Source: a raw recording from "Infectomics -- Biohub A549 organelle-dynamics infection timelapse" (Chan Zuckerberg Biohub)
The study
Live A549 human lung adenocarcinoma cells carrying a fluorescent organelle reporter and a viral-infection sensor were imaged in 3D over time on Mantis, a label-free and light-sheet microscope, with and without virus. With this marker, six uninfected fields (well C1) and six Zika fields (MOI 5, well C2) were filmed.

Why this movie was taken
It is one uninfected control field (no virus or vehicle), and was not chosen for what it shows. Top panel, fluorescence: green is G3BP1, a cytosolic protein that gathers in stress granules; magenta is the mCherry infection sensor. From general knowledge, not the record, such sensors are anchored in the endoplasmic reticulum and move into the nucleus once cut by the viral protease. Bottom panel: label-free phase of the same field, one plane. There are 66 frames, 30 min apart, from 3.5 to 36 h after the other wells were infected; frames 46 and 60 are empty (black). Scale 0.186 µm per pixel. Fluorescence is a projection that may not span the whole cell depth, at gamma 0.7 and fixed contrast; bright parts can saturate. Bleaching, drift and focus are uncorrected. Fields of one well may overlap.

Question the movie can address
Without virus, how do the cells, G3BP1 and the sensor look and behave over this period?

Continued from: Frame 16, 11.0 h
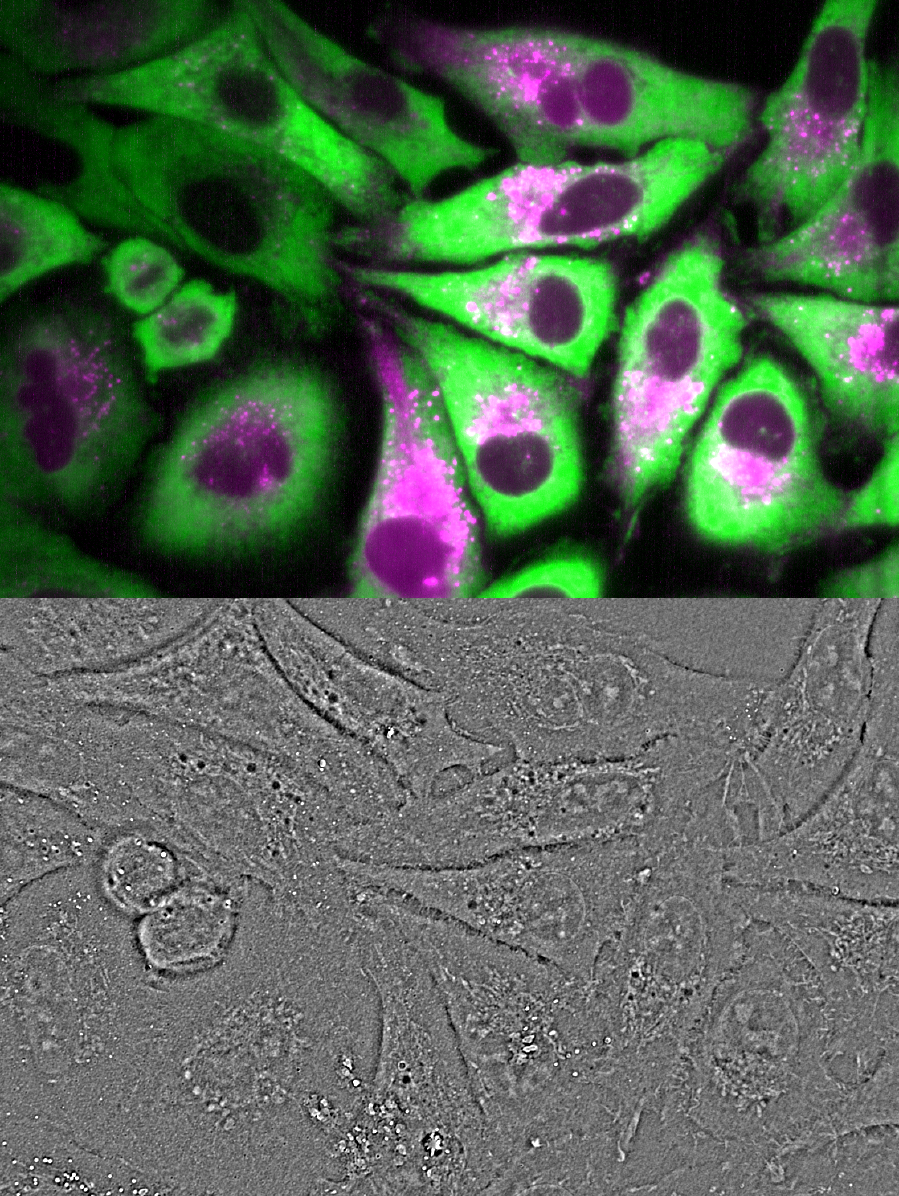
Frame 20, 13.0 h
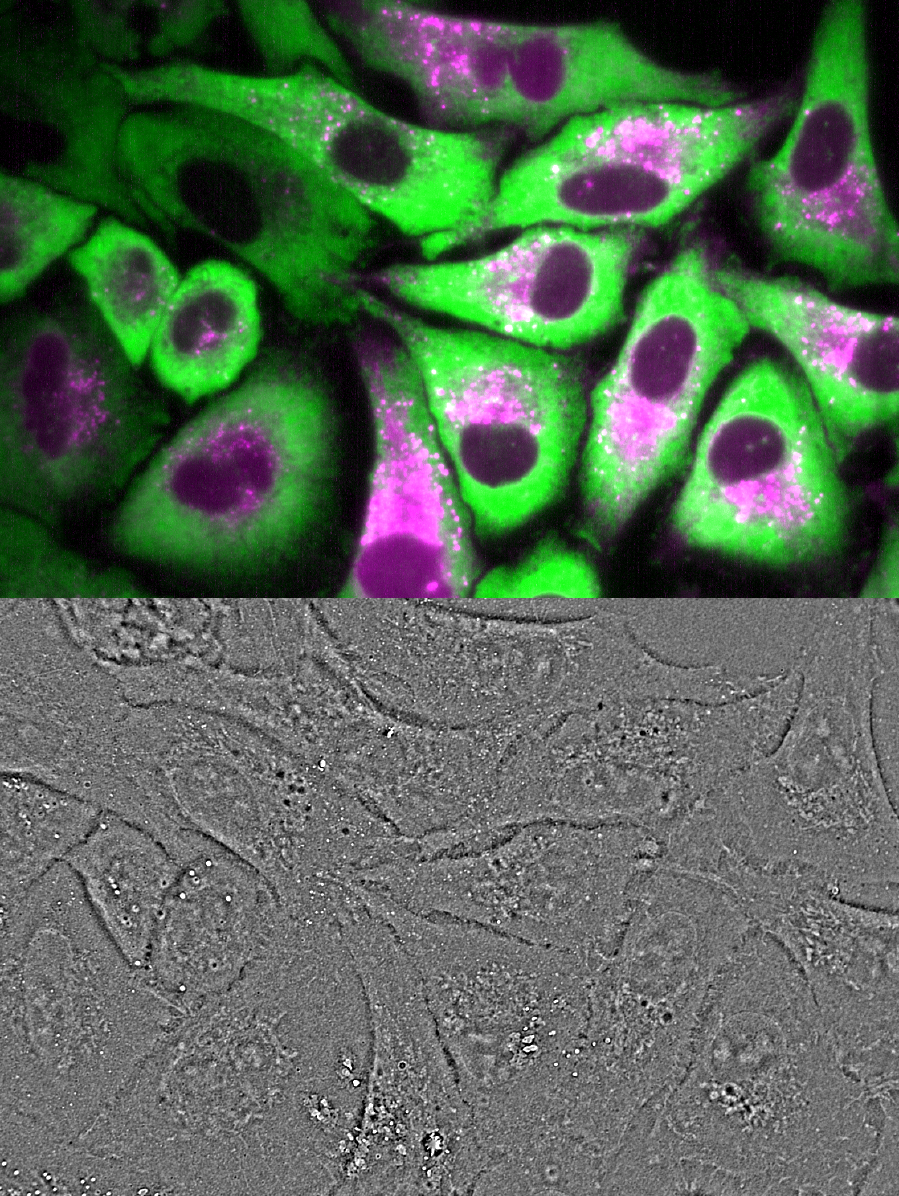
The fourth pair of daughters has re-entered interphase: within 30 min of the 11.0 h pair, they began flattening against each other, and by 13.0 h both have spread, with enlarged G3BP1-free nuclei. mCherry puncta overlie the lower nucleus, so they are probably cytoplasmic rather than imported sensor.

At the upper edge, a broad, flat cell still had one clear nucleus at 12.5 h; by 13.0 h it is blebbing vigorously and its nucleus is no longer distinct, as in the late cytokinesis seen at 4.5 h, though its fate is not yet shown.

The spindle-like cell above the wedge cell is repolarising. Its mCherry cluster swung from one end of the nucleus around to its upper flank while the opposite tail shortened and a thin mCherry-rich protrusion formed ahead. The nucleus tilted only modestly, and a punctum at its far end held its place, so organelles can move around a nucleus. This weakens the earlier idea that the two always turn together.

At upper left, one cell's nucleus advanced about 25 µm in two hours, while its neighbour's long ruffling process collapsed between 12.0 and 13.0 h.

G3BP1 remains dispersed, without clear stress granules, and nuclei show no obvious sensor gain.

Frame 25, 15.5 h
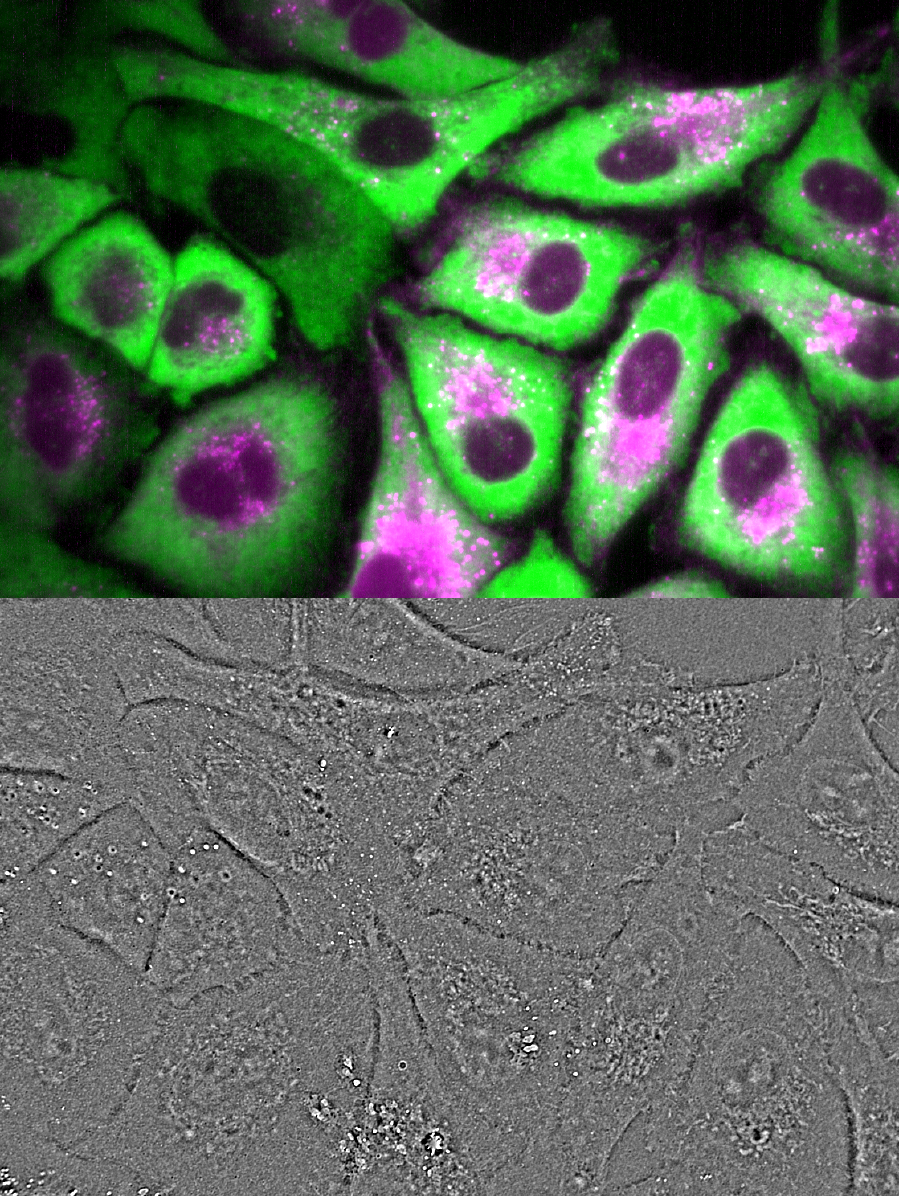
The upper-edge cell that was blebbing at 13.0 h has divided: by 13.5 h two G3BP1-free nuclei lie in its place, in smooth-edged cytoplasm crossed by a new border. Its blebbing was therefore late cytokinesis.

The wedge cell has withdrawn its last long process, becoming a compact polygon. The process was still extended at 13.5 h, was a short hook by 14.0 h and had been absorbed by 14.5 h. This speed suggests that its adhesions released and actomyosin pulled it in. The mCherry cluster stayed on the same side of the nucleus, so a process is not needed to hold it there. Probably the centrosome does.

The spindle-like cell has completed its turn: its rear shortened, its body advanced, and its cluster shifted from the nuclear flank to the leading side.

The fourth pair of daughters has kept enlarging and now shares a straight border, suggesting stable adhesion. In the right-hand daughter, the nucleus has bent into a crescent around its mCherry organelles, clear by 15.0 h, only four hours after division. Organelles or microtubules gathered there may be indenting it.

G3BP1 remains dispersed, with no clear stress granules, and nuclear sensor signal stays near baseline.

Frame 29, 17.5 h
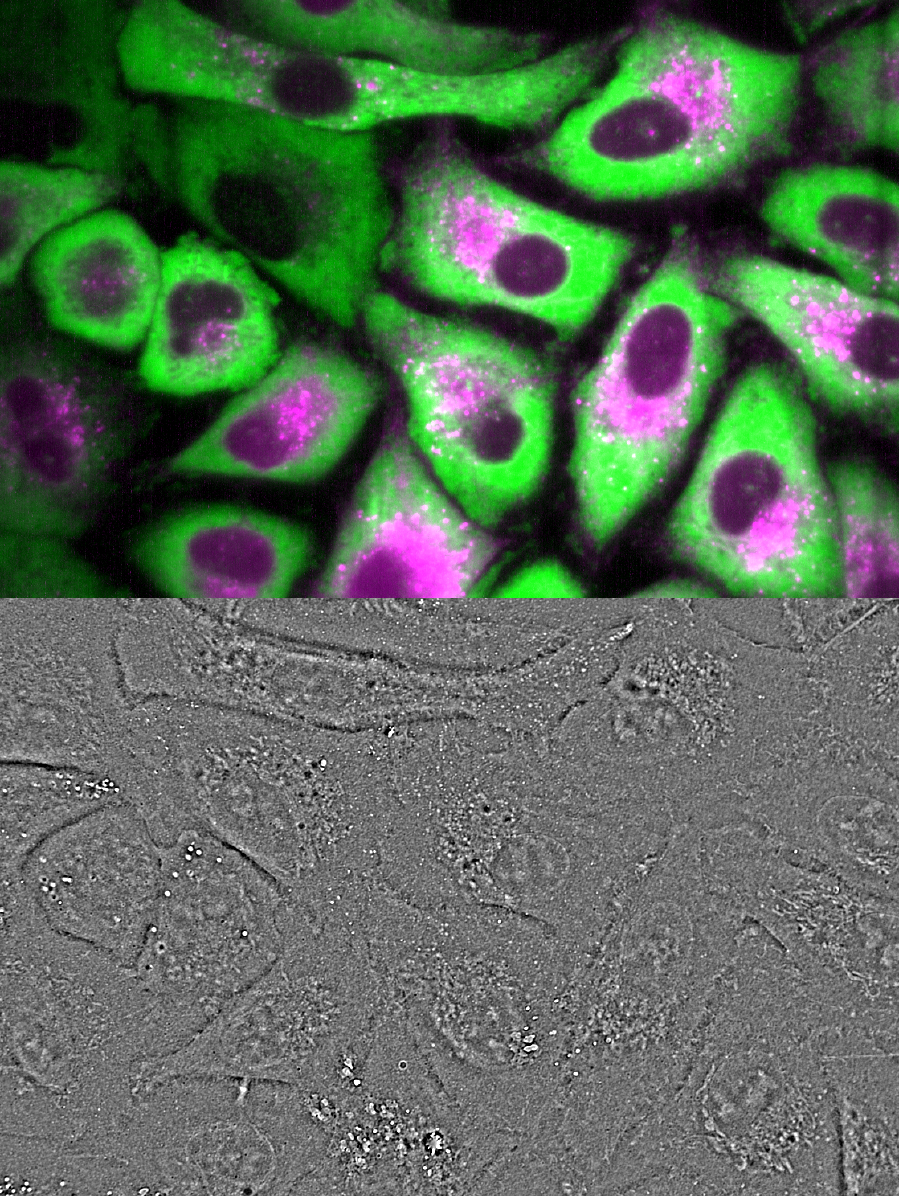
A fifth clearly seen interior cell has divided, the one with the lobed nucleus at lower left, so proliferation continues. At 16.0 h it was still flat with an intact nucleus, but its mCherry organelles had gathered into clusters at opposite sides. This is probably centrosome separation before mitosis, and supports the idea that these organelles follow the poles. By 16.5 h it was a sphere on fine retraction fibres, with a dark metaphase-like plate between two clusters. By 17.0 h two daughters were already spreading, each with a single nucleus, and by 17.5 h the nuclei were clearer. The upper daughter's organelles, initially split, had merged into one cluster facing away from its sister.

The fourth pair of daughters keeps its shared border apart from a small notch at one end, and the right-hand daughter's nucleus stays bent around its mCherry organelles. The elongated cell at the top pulled in its lower edge between 16.5 and 17.0 h.

G3BP1 stays dispersed, even in mitosis, without clear stress granules, and nuclei show no obvious sensor gain.

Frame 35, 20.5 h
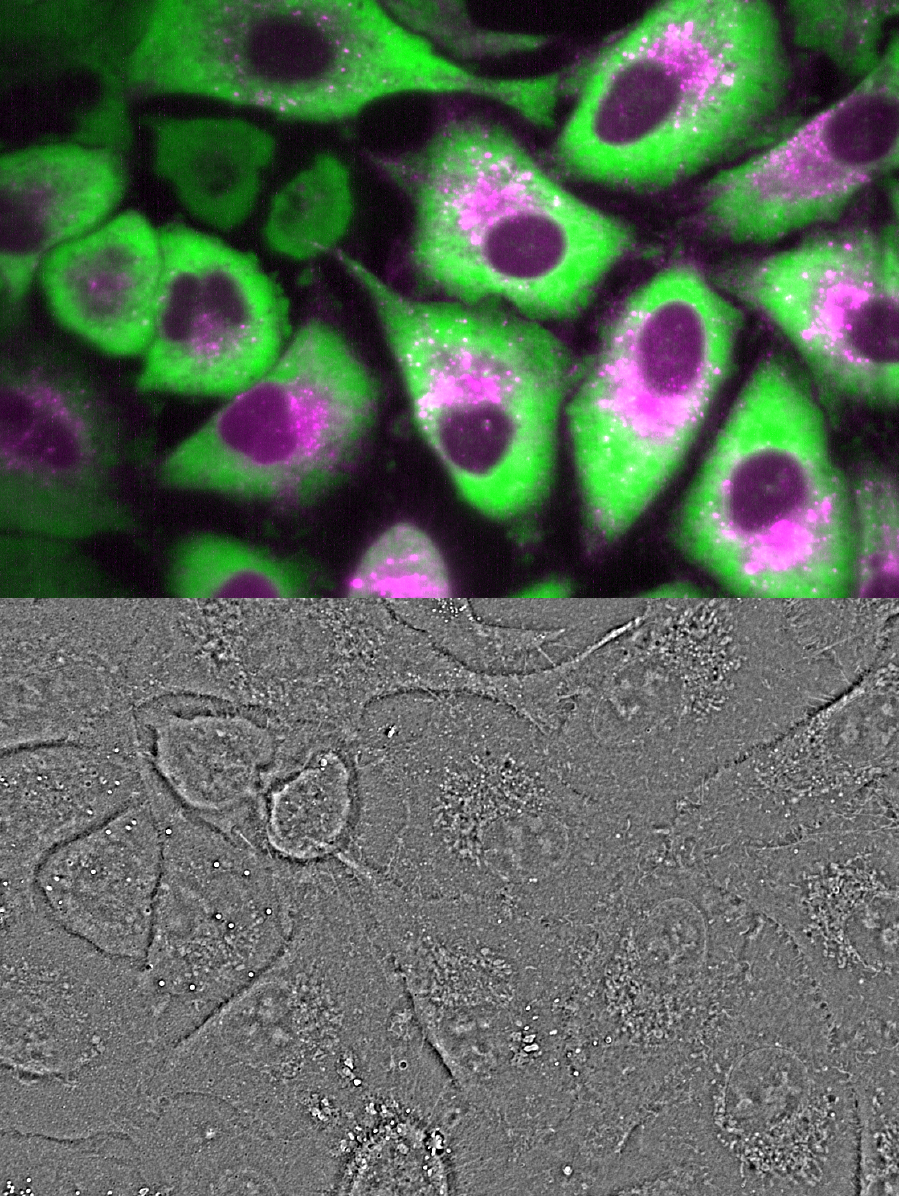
A sixth clearly seen interior cell has divided, the dim-G3BP1 cell with almost no visible sensor, so mitosis is not limited to strong reporter expressers. It was still flat at 19.5 h, with a G3BP1-free nucleus. By 20.0 h it had pulled in its margins and G3BP1 filled its interior, consistent with nuclear envelope breakdown. By 20.5 h it was two compact daughters, both still dim, the left one with a faint dark centre where a nucleus is probably re-forming.

Its retreat opened a gap, where the cell below narrowed its broad upper end into a thin process reaching a daughter, perhaps drawn out through a shared adhesion.

The mCherry-rich cell at the lower edge collapsed into a steep dome between 20.0 and 20.5 h. Mitotic rounding is likely, but its nucleus is out of view.

In the fifth pair, the upper daughter's nucleus has enlarged, fitting G1 growth. G3BP1 shows no clear stress granules. Intact nuclei show no sensor gain beyond a small rise at 18.5 h that also affects cell-free gaps, so it is not a cellular response.

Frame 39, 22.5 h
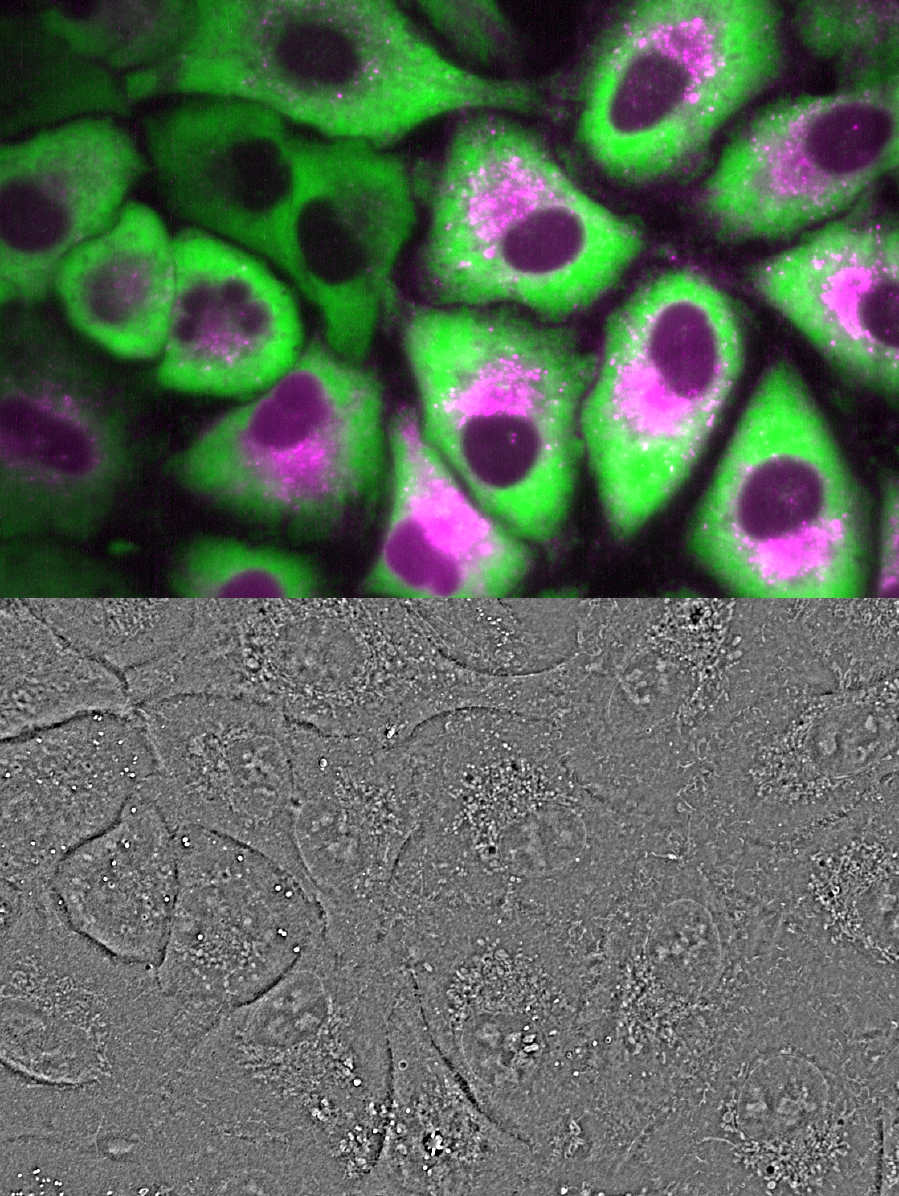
The sixth pair has completed exit from mitosis and is filling the gap its rounding opened. By 21.0 h both daughters had flattened, with nuclei excluding G3BP1; by 22.5 h the nuclei are larger and sharply bounded. As they advanced, the cell below gave up its thin process and regained a broad upper edge, so that reach was temporary.

The mCherry-rich cell went from dome to spread wedge by 21.0 h, and its nucleus enlarged by 22.5 h. This fits a daughter entering G1, although no sister is visible. That nucleus is again brighter than most, supporting high expression or leak over cleavage.

In the fourth pair's right-hand daughter, the crescent nucleus now appears as several G3BP1-free lobes around central mCherry organelles. Because it was a simpler crescent or two-lobed shape until about 20 h and the cell has not rounded, its folding is deepening within interphase; a deeply folded or multipart nucleus is likely. In the cell beneath it, the mCherry cluster swung from beside the nucleus to below it as the nucleus shifted upward.

No clear stress granules or nuclear sensor gain appear.

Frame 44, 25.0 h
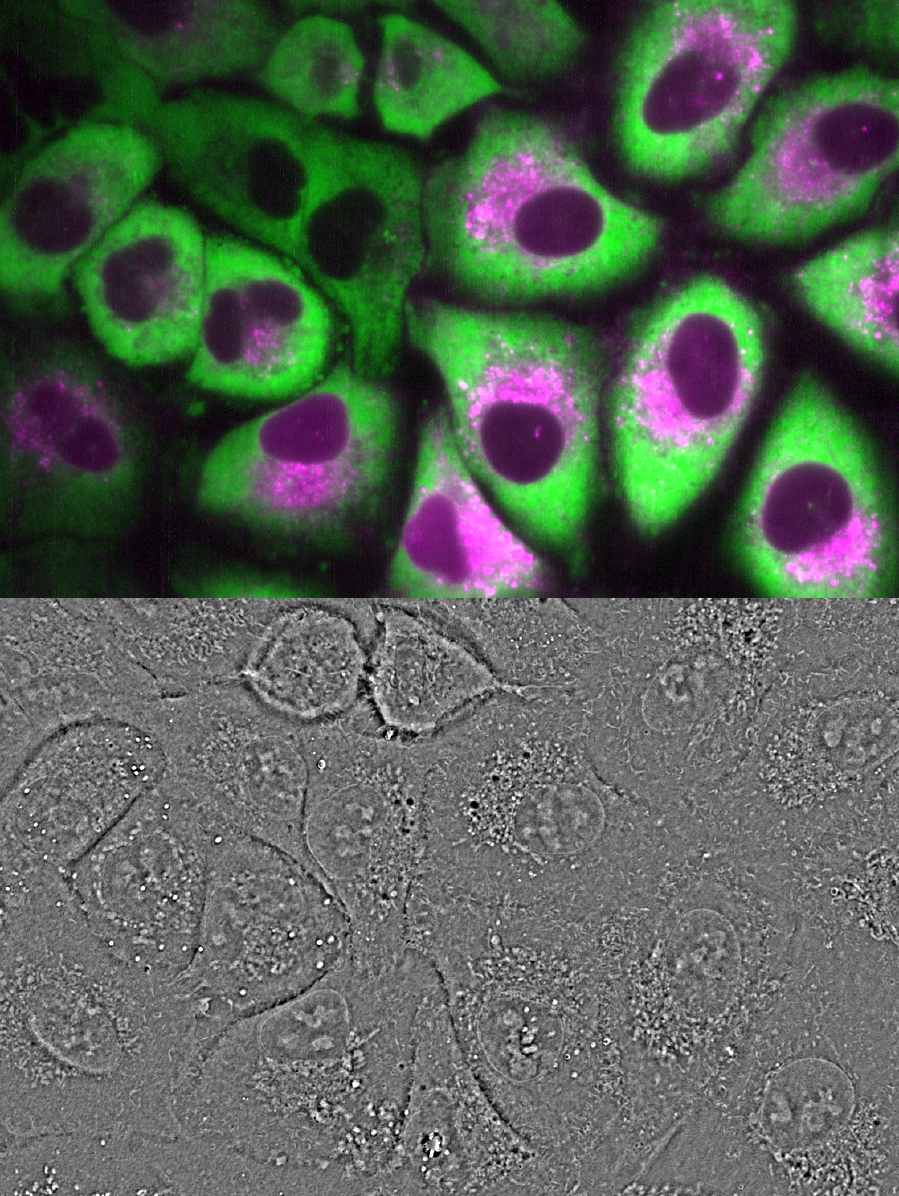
A seventh clearly seen interior cell has divided: the broad, elongated cell at the top, so closer packing has not stopped the cycle. It was still flat at 24.0 h, with a G3BP1-free nucleus. By 24.5 h it was a sphere on lateral retraction fibres, with G3BP1 through most of its interior. By 25.0 h two separate-looking daughters were already re-spreading, with small, G3BP1-free nuclei re-forming, so rounding to two cells again took about an hour or less. At the upper-left edge, a dim cell without a distinct nucleus at 22.5 h was compact with a small nucleus by 23.0 h and spread again by 23.5 h; it probably divided too, its sister out of view.

The lobed nucleus in the fourth pair's right-hand daughter has gone from several small lobes to two or three larger ones, with mCherry organelles still in the cleft. Its sister on the left now also shows a clear, indented nucleus. Both cells may have flattened, or their nuclei may be swelling and unfolding; lobe fusion cannot be excluded. The folding is therefore changeable within interphase.

The cells to the right mostly hold their shapes and cluster positions. G3BP1 shows no clear stress granules, and nuclear sensor signal stays near baseline.

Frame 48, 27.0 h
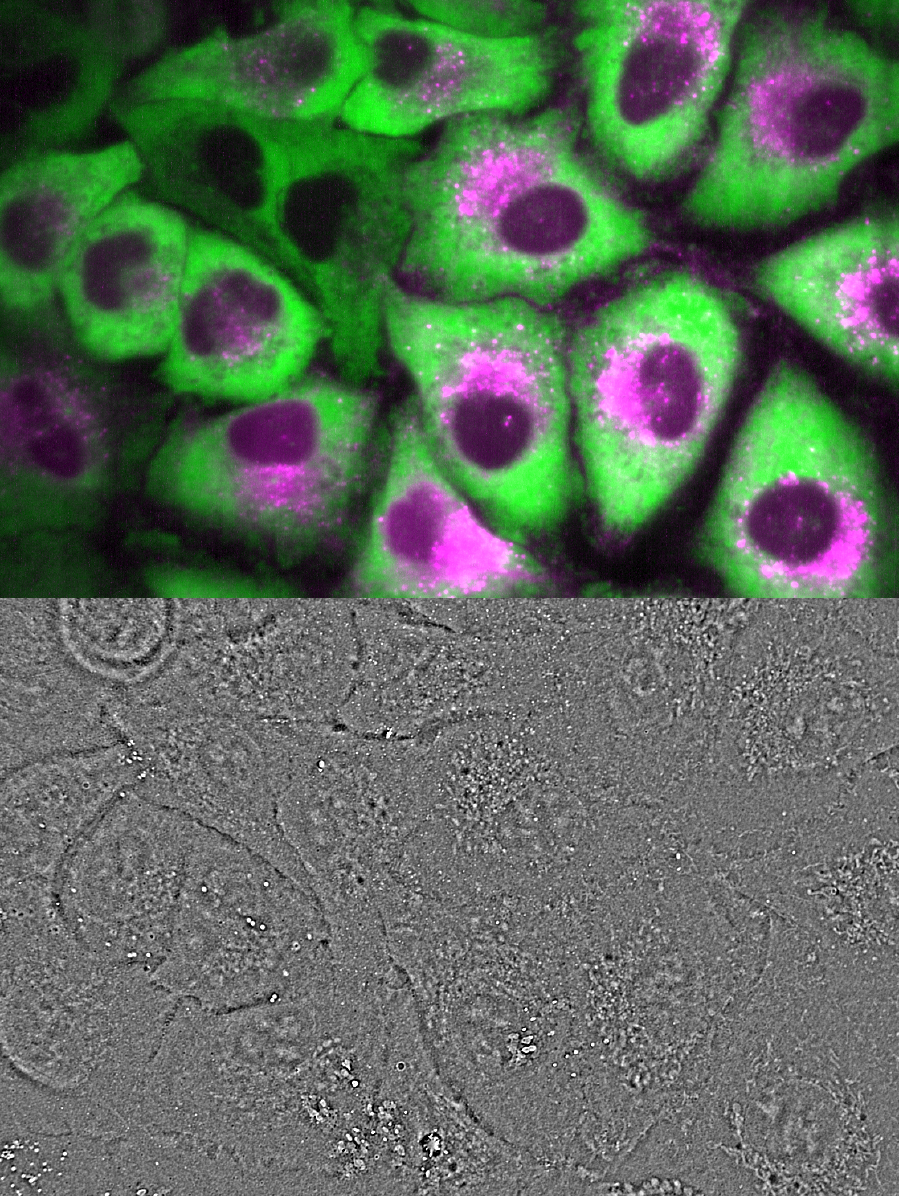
The seventh pair of daughters has settled into interphase. They met along a straight border by 25.5 h, then spread until the bright mitotic rim in phase was lost, and by 27.0 h their G3BP1-free nuclei have enlarged. The left daughter's mCherry puncta moved from the sister-facing side of its nucleus to the far side, so both daughters now have their organelles facing outward, another sign that cluster position after division is temporary.

At upper left, a low-G3BP1 cell has rounded between 26.5 and 27.0 h, seen as a ringed sphere in phase. It is probably entering mitosis, but no plate is resolved.

Puncta now overlie several nuclei, most clearly in the right-centre cell, while its nuclear background stays low. A focus shift, suggested by fading nucleoli and sharper cell margins, probably reveals organelles above or below the nucleus. Premitotic scattering is an alternative, since the teardrop cell looked like this at 3.5 h, just before it divided. Import would not be expected to give such puncta. The shift may also exaggerate narrowing gaps between cells and the apparent smoothing of the lobed nucleus. G3BP1 still shows no clear stress granules.

